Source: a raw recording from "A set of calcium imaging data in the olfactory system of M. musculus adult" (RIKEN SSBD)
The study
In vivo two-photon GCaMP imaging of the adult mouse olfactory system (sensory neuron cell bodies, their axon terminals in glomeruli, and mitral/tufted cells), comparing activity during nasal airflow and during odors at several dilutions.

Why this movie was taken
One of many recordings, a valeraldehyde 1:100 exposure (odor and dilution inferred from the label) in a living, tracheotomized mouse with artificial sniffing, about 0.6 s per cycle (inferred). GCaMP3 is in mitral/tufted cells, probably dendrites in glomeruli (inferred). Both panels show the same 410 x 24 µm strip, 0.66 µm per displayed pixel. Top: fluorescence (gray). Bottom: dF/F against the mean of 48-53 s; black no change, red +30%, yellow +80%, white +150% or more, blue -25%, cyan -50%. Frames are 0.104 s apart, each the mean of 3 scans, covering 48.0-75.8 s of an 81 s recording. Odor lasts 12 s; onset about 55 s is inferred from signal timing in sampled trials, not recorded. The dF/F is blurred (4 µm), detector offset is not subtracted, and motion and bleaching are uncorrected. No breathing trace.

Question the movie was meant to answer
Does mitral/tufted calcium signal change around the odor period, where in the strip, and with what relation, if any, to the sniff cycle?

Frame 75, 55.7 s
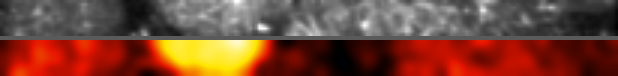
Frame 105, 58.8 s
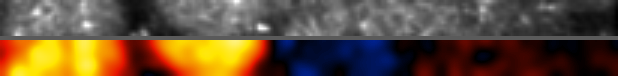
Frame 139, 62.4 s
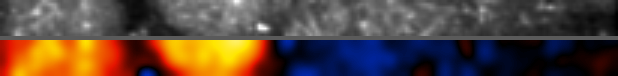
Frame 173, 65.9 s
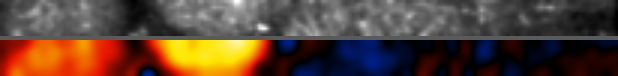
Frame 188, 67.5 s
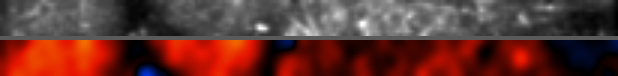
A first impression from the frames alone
Two valeraldehyde-driven glomeruli nearly alternate within each sniff, in a fixed order behind the stretch. My traces show that in each odor sniff the stretch crests first, the first glomerulus 0.1-0.15 s later and the group across the gap about 0.3 s after that, half of the 0.6 s cycle. The lag starts at recruitment (55.3 s versus about 55.6 s) and still holds at 66.3-67.3 s, although the second group's strength rises and falls in between. It is long compared with onset spreads between glomeruli in other work. If the lag holds while strength changes, latency may be set separately from rate, for example by receptor affinity or odor sorption, or by slow local circuits. Slow GCaMP3 may distort the lag, but probably not by half a cycle in one unit only.

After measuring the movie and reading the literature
Neighbouring smell units peak half a sniff apart
While a mouse smelled valeraldehyde, two neighbouring patches of its olfactory bulb lit up once per sniff but almost in alternation, about 0.3 s apart in a 0.6 s cycle, in all 80 sniffs measured across four recordings of the same spot.

Each sniff sweeps odor into the nose, and glomeruli fed by different receptors can answer at different moments of the cycle. The reader claimed that two valeraldehyde-driven regions of this strip almost alternate. They do: in 80 of 80 odor sniffs over four recordings, the group across the gap follows the first glomerulus by 0.2-0.4 s of a 0.6 s cycle, against a third expected by chance and 0 of 30 before odor. All four recordings show one field, so this is a repeat of trials and not of animals.

What could not be tested matters most for the meaning. There is one sniff rate, one dilution, no breathing trace and no imaging of the input, so the cause, and whether the delay is fixed in time or in phase, are open.

The stretch crests first, the first glomerulus 106-121 ms later and the late group a further 270-275 ms later in the main movie. A half-cycle lag could be a lead, but the late group is recruited 0.25-0.38 s later and its corresponding last peak comes 0.31-0.42 s later, in four of four movies. After odor the alternation mostly disappears, except in file 11, where 7 of 9 later sniffs keep it.

The raw-data processing does not create this. Averaging three scans delays all regions alike, display gamma does not change the lag and both halves of the strip agree. Phase steps at the gap instead of ramping with the scan. Unequal indicator decay explains about 7-33 ms; bleed-through and movement are too small.

Independence from strength is less secure. Lag is unrelated to the late group's oscillation amplitude in four of four movies, and to its mean level in three of four; in file 11 it falls as the level rises. Raw fits show a shorter lag at onset, partly a fitting effect of the steep rise. An upward drift survives removal of onset in only one movie.

Delayed sensory input fits the late onset and late final peak. Inhibition is possible too, as the late group's trough falls near its neighbour's peak; the deconvolved trough depends on the assumed decay and does not decide.

The record has no paper text. The probable source, 'Mechanosensory-based phase coding of odor identity in the olfactory bulb', is known to me only through citations. Stable glomerular latency orders are published. What is left is a clear, long-lag example, not a new phenomenon.

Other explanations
1) Slow GCaMP3: fitted decay constants 0.45-0.55 s (G1) and 0.38-0.83 s (L); such differences shift phase by about 7 ms (0.5 vs 0.8 s) to 33 ms (0.2 vs 1.0 s). As sole cause 0.03. Deconvolution with one shared tau cannot by itself exclude unequal kinetics; these bounds do. 2) Processing and excerpting: each frame averages 3 scans (0.104 s, 5.8 frames per cycle), which delays all regions alike; dF/F colours and their blur were not used; display gamma does not matter (lag identical to the millisecond for exponents 0.8, 1 and 1.25) and top and bottom halves agree within 7 ms. One scan lasts about 36 ms and there is no left-right ramp. The strip's short height and single plane mean that other parts of each glomerulus are unseen. 3) Motion or bleed-through: spot centroid moves 0.1-0.5 px at the sniff rate; subtracting up to 20% of G1 shifts the lag by less than 10 ms; gap rhythm 3-7% of L's. 2 and 3 together 0.03. 4) Inhibition from the early unit: L's trough falls near G1's peak. Deconvolved L returns close to zero between bursts at tau 0.5 s in three movies, but well above zero at 0.4 s and below at 0.8 s, so a tonic response carved by inhibition is neither shown nor excluded. 0.3. 5) Different mitral versus tufted contributions: cell type unknown, 0.1. 6) L leads by 0.3 s: contradicted by onset and offset in 4/4.

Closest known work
Nearest opened: PMC8059884 (passages read): glutamate onto mitral/tufted dendrites; latency differences between glomeruli visible in single trials and consistent across repeated inhalations. Same: stable glomerular order. Differs: awake onset spread 127 ms about the median (OSN 10-90% -91 to +189 ms), against a peak lag near 300 ms here. PMC6597857 (passages read): artificial inhalation, glomerulus- and odor-specific input latencies (OSN median 242 ms, IQR 197-321), wider mitral/tufted diversity; differs in slow single inhalations and pooled cells. PMC6397951 (passages read): juxtaglomerular onset latency set by glomerulus, spread about 150 ms. PMC7378796 (passages read): sniff-phase preference of terminals and output neurons. PMC12236928 (passages read): early and late glomeruli with different concentration dependence. PMC10957668 (passages read): mitral and tufted cells fire at different respiratory phases. PMC3610170 (opening and part of methods read): mitral/tufted GCaMP2, includes valeraldehyde 1:100; no glomerular lag in that part. Not opened: Iwata 2017, probable source; Spors 2006 (PMC6674558, not in the collection). Left as new: only this example, a neighbouring pair near half a cycle apart with 80/80 consistency in one field.

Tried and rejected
Rejected as causes: motion, bleed-through, scan skew, display gamma, saturation, repeated frames, unequal indicator decay. Narrowed: my earlier statement that the lag drifts upward in 3 of 4 movies depends on the onset window; without it 1 of 4. Weakened: independence from strength, contradicted by mean level in file 11. Inconclusive: the trough test for inhibition, whose answer depends on the assumed tau. My first event search allowed only 0.05-0.55 s, centred on 0.3 s; repeating it over the full cycle gave the same lags.

